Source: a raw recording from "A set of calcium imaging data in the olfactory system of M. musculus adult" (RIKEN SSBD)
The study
In vivo two-photon GCaMP imaging at several levels of the adult mouse olfactory system, comparing activity during nasal airflow (natural breathing, artificial sniffing or continuous flow) and during odors at several dilutions.

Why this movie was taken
It is one recording of an odor series, not chosen for what it shows, and may be uneventful. The mouse is tracheotomized, with artificial sniffing (inferred, one cycle per 0.6 s). The odor is eugenol 1:1000 (from the file name). GCaMP3 reports calcium in mitral/tufted cells, inferred to be their dendrites in glomeruli. Both panels show the same 509 x 509 µm field (1.99 µm per pixel). Left: gray fluorescence. Right: dF/F against the mean of 48-53 s; black no change, red to yellow to white increases, blue to cyan decreases. 88 frames, 0.429 s apart, cover 39.9-77.3 s of an 81 s recording. Stimulus times are not recorded; onset near 55 s is inferred from other trials of the series. A 3-frame running mean and slow scan hide single sniffs; flicker or banding may be aliasing. Motion and bleaching are uncorrected, and detector offset is not subtracted.

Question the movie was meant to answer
Does mitral/tufted calcium signal change around the presumed odor period, and if so where, when and in which direction?

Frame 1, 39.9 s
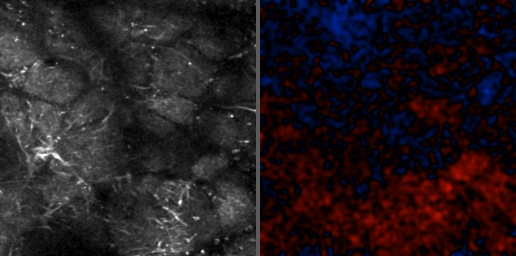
The mitral and tufted cells of the olfactory bulb send their apical dendrites into glomeruli, where each tuft normally receives glutamate from sensory axons sharing one odorant receptor. The GCaMP3 signal outlines these units here as rounded, finely textured patches, roughly 50-130 µm across, separated by darker gaps that probably hold unlabelled juxtaglomerular cells and vessels. The brighter threads crossing or branching between them are probably dendrites, and those near the left side converge on an especially bright branch point.

In other work, inhaled air alone can activate mechanosensitive sensory neurons, so bulb activity follows breathing even without odor (reviewed in PMC5179112), while periglomerular and short-axon cells restrain it. Eugenol should add input to glomeruli whose receptors bind it, and may suppress others through inhibition. The experiment tests which effect appears, and where.

At 39.9 s, about 15 s before the presumed odor, the network is at rest but not silent. Calcium is above the 48-53 s reference in two compact glomeruli on the right, by about 6% and 12%. A broader rise of about 8% fills the dendrite-rich lower glomerulus and its immediate neighbours but is absent from the tissue at the bottom left, so it partly follows glomeruli, as airflow-driven activity would. The slow scan can catch upper and lower lines at different sniff phases, and this first frame averages fewer scans than the rest, so single-sniff swings show through more.

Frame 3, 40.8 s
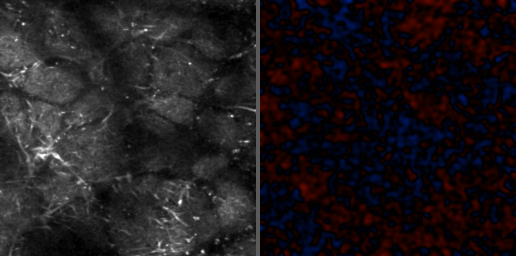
The mitral and tufted cells are settling back toward their reference calcium level, with no sign of odor-like recruitment. Of the two active glomeruli noted earlier, the smaller one, just above the dendrite-rich area, falls from about 12% above reference to 2% within 0.4 s and dims in the raw fluorescence too. The other keeps a faint excess that fades more gradually. The smaller tuft was probably caught at an active phase of its sniff cycle and then at a quieter one, with calcium cleared between by pumps and buffers; the fall looks steeper because the first frame averages fewer scans.

The surrounding rise weakens over the same interval, while the opposite side of the field shifts from mostly reduced to mixed or slightly raised. That shared swing supports an aliased sniff rhythm over slow bleaching. The smaller glomerulus may simply be more strongly coupled to sniffing than its neighbours, but one decline cannot establish that.

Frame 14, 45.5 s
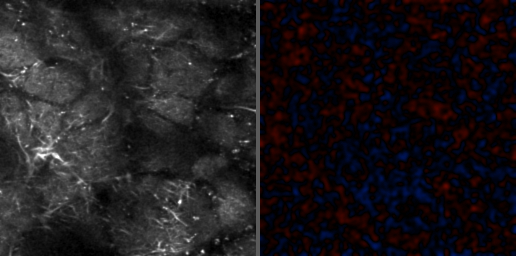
The mitral/tufted network stays in its resting, pre-odor state: no glomerulus builds a sustained calcium rise or fall over these 4.7 s. Weak GCaMP3 swings of a few percent recur instead. The dendrite-rich side rises at 41.6 s, eases, then rises again at 43.3 and 44.6 s, while reductions shift among the central glomeruli and by 45.5 s reach the upper part of that side. A 0.6 s sniff sampled every 0.429 s should reappear as a roughly 1.5 s rhythm, which fits this spacing. The swings are also strongest inside particular glomeruli, the small right-hand one, the lower right one and the dendrite-rich one, and weak in the dark gap between the last two, so they probably reflect airflow-driven input to those tufts; in-plane tissue movement is too small to explain them.

The larger of the two glomeruli noted earlier has a faint excess again at 45.5 s but little at 43.3-43.8 s, so its activity may wax and wane, though the change barely exceeds the flicker. The smaller glomerulus keeps swinging by a few percent on the 1.5 s rhythm, more than its neighbours, which supports its stronger coupling to sniffing.

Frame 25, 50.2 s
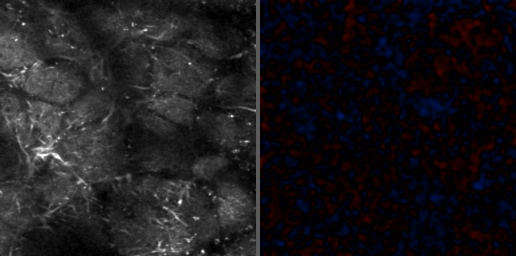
The mitral/tufted network is still at rest, with its tufts fluctuating around baseline and none building a lasting response. The larger glomerulus followed earlier keeps its slight GCaMP3 excess to 46.3 s, loses it by 47.2 s, and dips below reference at 50.2 s. This supports waxing and waning: its dendrites probably receive varying airflow-driven glutamate, with calcium cleared between bouts.

A dimmer glomerular area near the upper right corner reverses the other way, reduced at 47.6 s and slightly raised at 50.2 s, while the larger glomerulus is low. Opposite signs in nearby tufts could reflect different sniff phases or inhibition between glomeruli, but aliased sniffing or slight tissue movement would also do this, and weak resting signal exaggerates dF/F.

The broad swing persists: the lower dendrite-rich region is raised at 47.6 and 49.4 s, then near or below reference at 50.2 s. From 48 s the cells are being compared with a mean that includes these moments, so near-zero change is partly built in.

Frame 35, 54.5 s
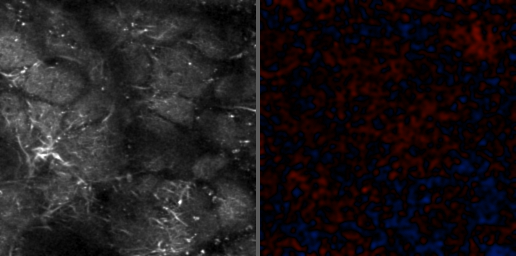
The mitral/tufted network stays near rest to 54.5 s, just before the presumed odor, with no sustained glomerular response. The larger glomerulus returns from its dip by 51.1 s and shows only a slight GCaMP3 excess at 53.2 s, consistent with intermittent, perhaps airflow-driven, input.

A dim glomerulus near the right edge rises compactly at 53.2-53.7 s and is back near reference by 54.5 s. The one above it, near the upper right corner, falls below reference at 51.1-51.5 s and is clearly raised at 54.5 s. These tufts may receive input at different times, but both have weak resting signal, which exaggerates dF/F, so the latest rise must persist to count as odor recruitment.

The lower right region dips at 51.5, 53.2 and 54.5 s and partly recovers between dips, further supporting an aliased sniff rhythm of roughly 1.5 s. The wider excess after 53 s crosses the dark gaps, so diffuse background or slight movement explains it better than selective eugenol input.

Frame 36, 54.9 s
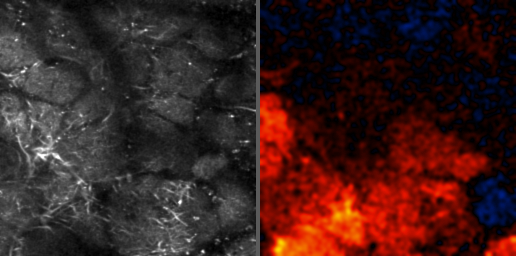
The mitral/tufted network leaves rest abruptly: within one frame, calcium rises across the lower half of the field, far beyond the earlier swings and close to the presumed eugenol onset. A glomerulus at the left edge, the dendrite-rich lower glomerulus, the small one above it and another in the lower right corner also brighten in raw GCaMP3, so this is real recruitment. Eugenol-sensitive axons are probably releasing glutamate that depolarizes these tufts and opens calcium channels.

The left-edge glomerulus responds with a sharp border, as receptor-specific input should. The largest fractional rise, about 45%, lies in tissue at the bottom left that is dim at rest. Its raw brightening is comparable to that of the other responders, so low resting signal enlarges the percentage but real activity underlies it, probably in a glomerulus that is quiet or sparsely labelled at rest.

One lower right glomerulus falls below reference, by about 6%, and dims while its neighbours rise, suggesting inhibition between glomeruli, though it was already slightly low at 54.5 s. The upper field stays quiet, but if scanning runs downward, its lines may simply precede odor arrival. The upper right corner's rise has faded to about the level of its flicker, so it was not recruitment.

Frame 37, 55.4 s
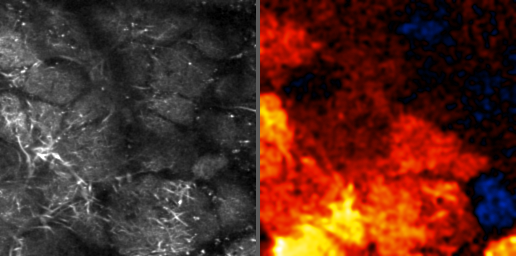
The mitral/tufted response is deepening and becoming selective for particular glomeruli. The left-edge tuft climbs further, and an upper-left glomerulus, near reference at 54.9 s, now rises and brightens in raw GCaMP3; its one-frame lag fits a downward scan that passed it before the odor arrived. The oval glomerulus between them stays near reference despite its clear resting signal. Since it lies between two responders, scan timing cannot explain its silence. Its sensory axons probably bind eugenol weakly, or inhibition cancels their drive.

The central-right glomerular area also rises, with a clear border against its quiet neighbours, as receptor-specific input would produce. The bottom-left tissue, dim at rest, doubles its rise to about 90%, and its strong raw brightening makes recruitment a better reading than haze. The 3-frame mean may make a sharp onset look gradual.

The lower right glomerulus stays below reference with a well-defined edge while its neighbours climb, and a patch near the top of the field is faintly reduced too. That strengthens the case for inhibition, probably through local interneurons, although reduced sensory drive remains possible. In other work, output neurons receive strong lateral inhibition from only a handful of scattered glomeruli (PMC6367436), which would suit so local an effect. Most upper right tufts stay near reference.

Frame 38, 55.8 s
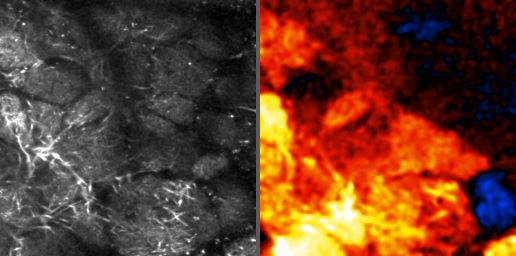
The mitral/tufted response is still growing and has recruited a new glomerulus. An elongated tuft beside the bright dendritic branch point was indistinguishable from its surroundings at 55.4 s. It now stands out with a sharp border and brightens in raw GCaMP3, about 0.9 s after the first responders. Its receptor may bind eugenol more weakly and need more odor or another sniff, or slower excitation within the glomerulus may delay it. The 3-frame mean blurs the exact onset but should not by itself create this lag between glomeruli.

The left-edge and upper-left tufts climb further. Calcium also rises along the thread leaving the left-edge tuft, probably an apical dendrite carrying spikes between tuft and soma, so its output neurons are probably firing.

The oval glomerulus stays near reference between these responders, and the lower right one falls slightly further. Suppression deepening as excitation grows fits inhibition between glomeruli, though reduced sensory drive remains possible. The upper right tufts remain largely unrecruited.

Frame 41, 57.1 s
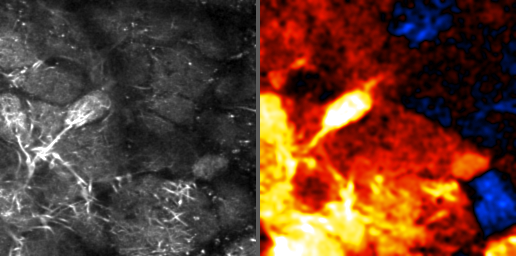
The mitral/tufted response is now redistributing: one late glomerulus surges while several early responders fade. The elongated tuft climbs from a modest rise to one of the field's strongest by 57.1 s, with most of the gain before 56.7 s, and brightens clearly in raw GCaMP3. Its late start therefore does not mean weak drive, as I suggested earlier; slow odor arrival at its receptors or delayed excitation within the glomerulus fits better.

Calcium also rises along the thread joining this tuft to the bright branch point, probably apical dendrites carrying spikes between tuft and somata.

The upper-left tuft and central-right area decline after 56.2 s, while the left-edge tuft stays high. The small glomerulus above the dendrite-rich one holds its rise and now stands out. Adaptation or growing inhibition could cause the fading. The lower right glomerulus stays suppressed, and an upper-field patch below reference enlarges, consistent with spreading inhibition, though drift could contribute there.

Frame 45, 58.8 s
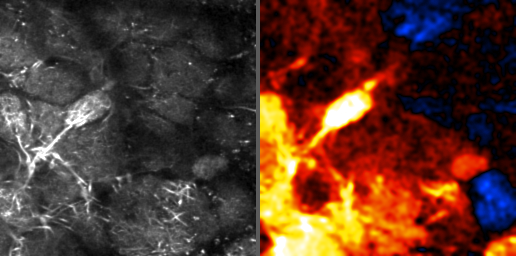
The mitral/tufted response is narrowing onto a few strongly driven glomeruli while weaker or diffuse activity decays. The elongated tuft keeps its high GCaMP3 signal and the left-edge tuft fades little, so their sensory input probably continues; saturation of the dF/F display could hide modest changes in the elongated tuft. The upper-left tuft and central-right area sink further toward reference, and the small right-hand glomerulus, which had held its rise, weakens by 58.8 s. Adaptation of sensory axons or feedback inhibition could produce this sharpening.

A compact structure at the elongated tuft's far end climbs until it stands apart as a bead about 20 µm across. It could be an external tufted cell body or a dendrite crossing the focal plane, filling with calcium after the tuft.

A round glomerulus below the branch point drops toward reference among active neighbours. The lower right glomerulus stays suppressed and the upper patch broadens slightly, so inhibition, or reduced sensory drive, outlasts the early excitation.

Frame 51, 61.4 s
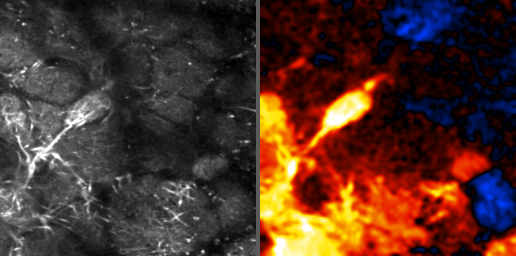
The mitral/tufted network is slowly coming down from its peak, but the main eugenol-driven glomeruli remain strongly active more than 6 s after onset. The elongated tuft declines gradually, first toward its far end, while the part nearest its apical dendrite keeps the highest GCaMP3 signal. Its input is probably adapting rather than stopping, and thicker branches near the trunk may clear calcium more slowly. The left-edge tuft fades only slightly.

The diffuse rise across the middle of the field drains toward reference, exposing a thin, curved process beyond the bead that still holds raised calcium. That favours a neurite running through the bead, or a juxtaglomerular cell with its process, over out-of-focus haze.

The small right-hand glomerulus is about as active as at 58.8 s, so its earlier weakening has not continued. The lower right glomerulus and upper patch stay suppressed. Faint reductions spread among the right-hand tufts, where inhibition, bleaching or drift could contribute.

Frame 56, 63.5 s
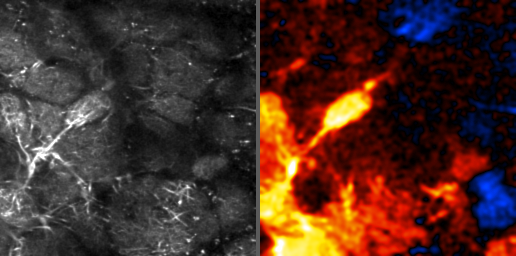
The mitral/tufted response is decaying at different rates, with no glomerulus newly recruited or abruptly switched off. The elongated tuft and the left-edge tuft each lose about a sixth of their GCaMP3 excess over these 2.1 s and the lower left region eases with them, while the dendrite-rich glomerulus, the small one above it and the one in the lower right corner lose roughly a third. A decline more than 8 s after onset suggests continuing sensory input that is gradually adapting, more in some channels than in others, although GCaMP3's own slow decay adds some lag. In other work, mitral/tufted habituation to a prolonged odor reflected reduced input from the nose (PMC4585128).

The diffuse rise across the middle of the field drains further, and the process beyond the bead fades while the bead itself stays raised. In the dendrite-rich glomerulus, individual branches still stand out above the weaker signal between them, so calcium remains highest in particular dendrites.

The lower right glomerulus and upper patch stay suppressed, consistent with maintained inhibition or reduced sensory drive. The faint reduction beside the central-right glomeruli, however, largely disappears by 62.3 s. My earlier mention of spreading reductions there was therefore premature: bleaching would not reverse, so a weak, passing change is likelier.

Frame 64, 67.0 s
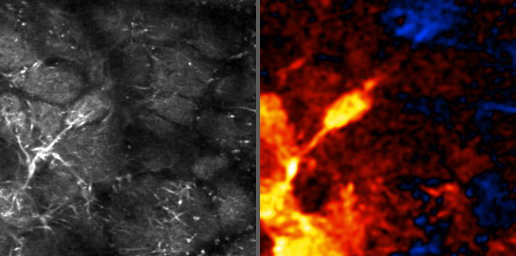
The mitral/tufted network holds its odor pattern until 66.6 s, then begins to let go of it by 67.0 s. Within that one frame the small right-hand glomerulus, the dendrite-rich glomerulus and the one in the lower right corner each lose about half of their GCaMP3 excess. The suppressed lower right glomerulus moves the opposite way, from about -16% to -5%, and brightens in raw fluorescence. Neighbours with opposite responses converging on baseline together fit a shared cause, probably eugenol leaving the nose about 12 s after onset. Bleaching cannot explain this recovery, which strengthens the case that the suppression was tied to odor, through inhibition or reduced sensory drive.

The elongated and left-edge tufts remain strongly active, having only eased down. Stronger or lingering input, or slow calcium clearance and GCaMP3 decay, could sustain them. The oval glomerulus, held only about 8% above reference through the odor, edges up to about 14%. The upper patch stays suppressed; a downward scan may have passed it before the change.

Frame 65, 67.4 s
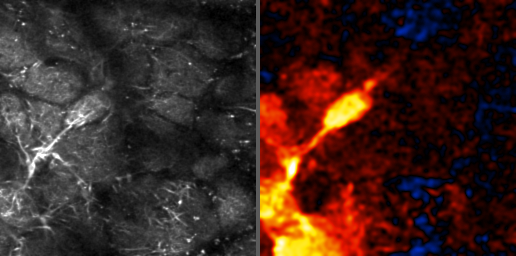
The mitral/tufted network is now reorganizing as the odor pattern breaks up, and the oval glomerulus that was only faintly raised during the odor becomes clearly active. Its GCaMP3 signal climbs from about 14% to 20% above reference across the whole tuft and brightens in raw fluorescence. This looks like an off response: release from inhibition, probably by juxtaglomerular interneurons, may let resting or airflow-driven input excite its dendrites. It must persist to be more than a sniff-linked fluctuation, but it favours inhibition over simple insensitivity to eugenol.

The left-edge tuft drops sharply after seconds of slow decline, from about 50% to 31%, so its input has probably fallen. The lower right glomerulus reaches reference and the upper patch's suppression weakens, as expected if the odor is leaving.

The elongated tuft does not fall at all: after its long decline it turns upward, from about 70% to 78%, most clearly near its apical dendrite. Neither slow calcium clearance nor GCaMP3 decay can produce a rise, so its dendrites are receiving fresh excitation or losing inhibition, as in the oval tuft beside it.

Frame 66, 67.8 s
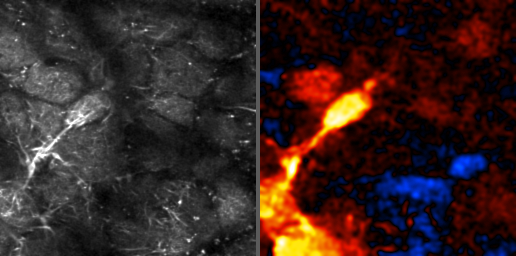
The mitral/tufted network is partly reversing sign, and several glomeruli that were weak or suppressed during the odor now rise. The left-edge tuft falls from clearly raised to around reference, and the small right-hand glomerulus and the upper part of the dendrite-rich one beside it drop below baseline, by nearly 20% and about 14%, with all three dimming in raw GCaMP3. Meanwhile the oval glomerulus rises to about 25% within a sharp border, the lower right one goes above reference, and the upper patch's suppression is gone. The larger right-hand glomerulus and one near the upper right corner, both quiet at the end of the odor, rise by about 10%.

The elongated tuft climbs too, reaching about 87% and brightening in raw fluorescence with its apical dendrite, while its left-edge neighbour collapses. Its activity is therefore not just outlasting the odor but surging as the odor leaves. Release from inhibition is the simplest reading for all these rises, though a changed sniff phase or odor lingering at some receptors could contribute. In other work some juxtaglomerular neurons also respond to odor offset (PMC3578271).

The undershoots probably reflect inhibition outlasting excitation, adapted sensory axons or after-hyperpolarization. Falls this fast exclude bleaching.

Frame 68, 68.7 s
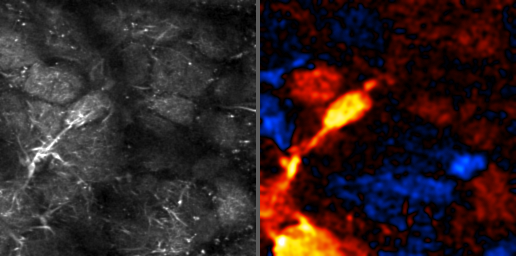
The mitral/tufted network is still switching off, with each glomerulus on its own schedule. The left-edge tuft, among the first recruited, sinks steadily to about 12% below reference, confirming a true undershoot; inhibition outlasting excitation, adapted axons or after-hyperpolarization remain candidates. The active lower left area now splits: its upper part loses half of its GCaMP3 excess and dims in raw fluorescence, while the glomerulus below it stays strongly raised. The elongated tuft comes down from its offset surge, from about 87% to 70%, and its apical dendrite eases with it, so the extra excitation at odor's end lasted only about a second.

The oval glomerulus holds its rise but stops growing, and the lower right one strengthens to about 13% above reference. The upper patch also swings from suppression to about 5% above reference. All three were quiet or suppressed during odor, so rebound after release from inhibition is likely. The larger right-hand glomerulus and the one near the upper right corner are already fading from brief rises of their own.

The small right-hand glomerulus stays about 20% low, and the adjoining upper part of the dendrite-rich glomerulus stays reduced with it, so both excited neighbours share an undershoot. A weak reduction also appears in the upper field, but beside the recovered patch rather than within it.

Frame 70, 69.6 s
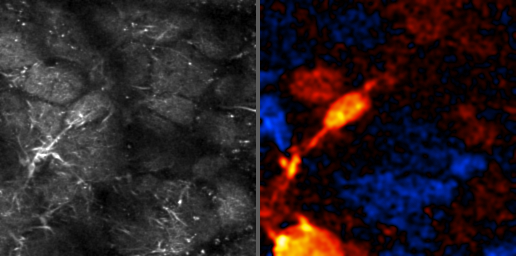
The last strongly active mitral/tufted cells are now switching off. The elongated tuft falls from about 70% to 46%, its apical dendrite and the branch point lose GCaMP3 signal with it, and the tuft also dims in raw fluorescence. A decline shared along the whole path suggests that spiking in these output neurons is falling as tuft excitation fades. The fall began from the surge at 67.8 s, when the left-edge tuft had already collapsed, so lingering odor, prolonged excitation within the glomerulus or release from inhibition may have sustained it. The bottom-left glomerulus also declines but stays strongly raised, while the area above it drains close to reference.

The opposite-sign aftereffects are easing too. The small right-hand glomerulus recovers partway from its undershoot, as it would if inhibition or after-hyperpolarization were wearing off, while the left-edge tuft stays reduced. The oval glomerulus fades by about a third, to 16%. The lower right one loses most of its excess, so its rebound was brief, whereas the upper patch, also suppressed during the odor, is still slightly above reference.

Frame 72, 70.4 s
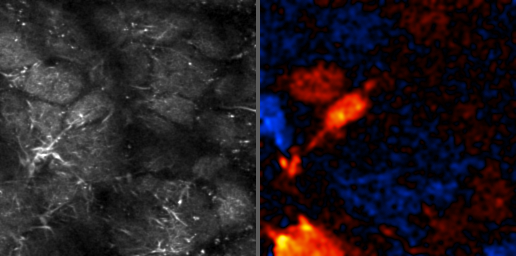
The mitral/tufted network continues to wind down, with excitation draining from the last active cells and one undershoot nearly over. The elongated tuft falls from about 46% to 33%, and its apical dendrite and the branch point lose about half of their remaining GCaMP3 signal. The process below the branch point falls close to reference, so spiking in these output neurons is probably still waning. With input already falling, calcium clearance and indicator decay may now help set this pace. The bottom-left glomerulus eases but remains the most strongly raised, so its excitation is outlasting the others'.

The small right-hand glomerulus climbs to within about 5% of reference while the left-edge tuft stays clearly reduced. The after-effect therefore has a different duration in each glomerulus, as local inhibition or after-hyperpolarization could produce.

The oval glomerulus has now held an excess for about 3 s, too long for a single sniff-linked fluctuation, which supports a sustained off response, although it has fallen to about 15%, well below its peak of 25%. The lower right one is only faintly raised, as its rebound ends.

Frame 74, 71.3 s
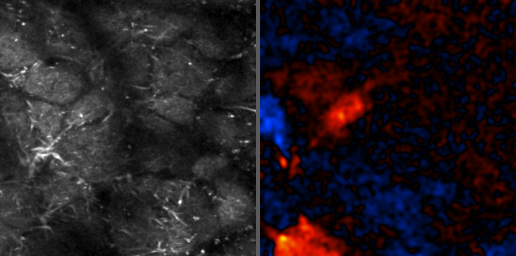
The mitral/tufted network is nearing rest: the late excitation and the off response now fade together. The elongated tuft loses more GCaMP3 signal, mostly after 70.9 s, and its apical dendrite drops almost to reference while the tuft core stays raised. Spiking along the dendrite has probably nearly stopped, leaving residual calcium or weak local input in the tuft. Small spots also stay raised at the branch point, probably residual calcium in compact stretches of dendrite, since in-plane movement is too small to create them.

The oval glomerulus weakens from about 15% to 8% and loses its sharp border about 4 s after its rise began, as expected if its release from inhibition was transient. The faint excess now crossing the gap around it and past the bead is more likely aliased sniffing or out-of-focus signal.

The left-edge tuft remains reduced with little recovery, so its after-effect is outlasting the oval tuft's rebound. The bottom-left glomerulus eases but is still the most active, while the area above it slips slightly below reference.

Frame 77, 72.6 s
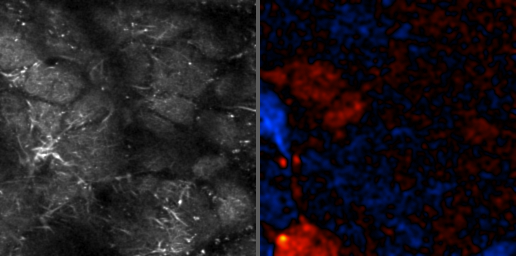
The elongated tuft is losing the last of its odor-driven excitation, while the oval glomerulus keeps a small remainder of its off response. The elongated tuft's GCaMP3 excess falls steadily from about 22% to 9%, ending level with the oval one's, and its apical dendrite is now near reference. The decline reaches the whole tuft, so calcium clearance is probably outpacing any remaining input.

The oval glomerulus stands out again by 72.1-72.6 s, about 5 s after its rise began, mainly because its surroundings have darkened: its own excess is flat at about 8%, a third of its peak and close to its level during the odor. Weak release from inhibition may persist, though slow drift could add to it. The thin process beyond the bead, visible again at 71.7 s, then fades, so part of the excess there was residual calcium in a neurite.

The left-edge tuft's undershoot does not recover. The bottom-left glomerulus eases again but remains the most active. A faint thread between it and the branch point may be a dendrite. The right-hand glomeruli swing briefly above reference and back, consistent with aliased sniffing.

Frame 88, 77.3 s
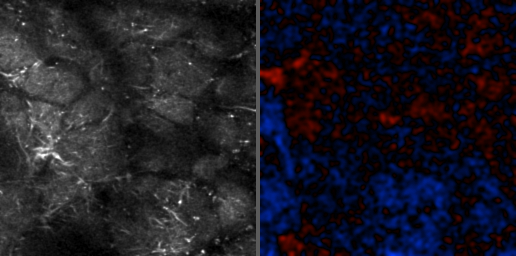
The mitral/tufted network is returning to its resting state, with two after-effects remaining. The elongated tuft's GCaMP3 signal reaches near reference by about 74.3 s, and the bottom-left glomerulus, the last strongly active one, shrinks to a small remnant by 77.3 s. The spots at the branch point are gone by then too, so residual calcium has been largely cleared.

The oval glomerulus fades gradually to a faint, patchy excess of about 3%, so its off response was long but transient. The left-edge tuft's undershoot weakens only slowly, from about 14% to 8% below reference. The thread leaving it, probably its apical dendrite, is also reduced, suggesting less firing in its output neurons through lasting inhibition or after-hyperpolarization, though bleaching or drift could contribute.

The small right-hand glomerulus rises compactly near 73.0, 74.7 and 76.0 s, dipping between, which is the roughly 1.5 s rhythm that sniffing should show after aliasing. Its tuft is therefore probably receiving airflow-driven input again, as before the odor. The broad reduction across the lower right at 77.3 s resembles the swings at rest and is exaggerated because the last frame averages fewer scans.

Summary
Mitral and tufted cells send apical dendrites into glomeruli, where sensory axons excite them and juxtaglomerular interneurons can restrain them. From 39.9 to 54.5 s their GCaMP3 signal only fluctuated by a few percent, partly on the 1.5 s rhythm that aliased sniffing should give. That rhythm was strongest in the small right-hand, lower right and dendrite-rich glomeruli and weak between them, so it probably reflects airflow-driven input. At 54.9 s calcium rose abruptly in the left-edge and lower glomeruli. An elongated tuft joined at 55.8 s and was among the strongest by 57.1 s, with calcium also raised along its apical dendrite, probably reflecting spiking. A lower right glomerulus and an upper patch fell below reference, while an oval glomerulus rose only about 8%. Excitation then narrowed and declined, faster in some glomeruli than in others, probably through adaptation.

From 67.0 s the pattern broke up. The left-edge and small right-hand tufts dropped below reference, the lower right glomerulus and upper patch swung from suppression to a brief excess, and the oval one became active. The elongated tuft surged again to a second peak at 67.8 s, then fell to near reference by about 74.3 s. At 77.3 s a left-edge undershoot and faint remnants persisted.

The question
Yes: mitral/tufted calcium changes in both directions, glomerulus by glomerulus, around the presumed odor period. Rest (39.9-54.5 s) lacks any sustained response. Increases start at 54.9 s, mainly in the left and lower field, and many last until about 67 s (61.4 s shows the mature pattern). The lower right glomerulus and upper patch decrease, by about 17% and 13%, while the oval glomerulus rises mainly after 67.0 s (67.8 s).

The movie answers where, when and in which direction clearly. Two other eugenol trials of the same field repeat the main pattern, including the onset, suppression, undershoots and offset rises, so these are not accidents of one trial. In-plane movement stays below about 0.3 µm and cannot explain them. Attribution to eugenol remains partial: stimulus times are unrecorded and there is no blank. Sub-second timing is blurred by averaging and scanning, and small late changes may be drift.

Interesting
1. The oval glomerulus is only weakly raised during odor, then jumps to about 25% as the pattern breaks up and decays over several seconds. Inhibition may mask its input and release it at offset. I am confident of the rise, moderately of the cause. Imaging its sensory axons, or locally blocking GABA receptors, would separate hidden input from late odor arrival.

2. The elongated tuft reaches half its rise about 0.75 s after the left-edge tuft, then turns upward again at offset, from about 68% to 87%, just as that neighbour collapses. Both features recur in the other two trials, with a smaller offset rise. It may be strongly driven but partly restrained by its neighbours during odor, or follow a different sniff phase. The timing is secure, the mechanism open. Faster imaging of axons and tufts, across concentrations and odor durations, could separate these.

3. The small right-hand glomerulus and its lower right neighbour respond with opposite signs, and both cross baseline near 67 s, one into an undershoot and the other into a rebound. They may be linked by lateral inhibition, but this is tentative: separate inputs would look similar. Optogenetic drive of the first while imaging the second would test it.

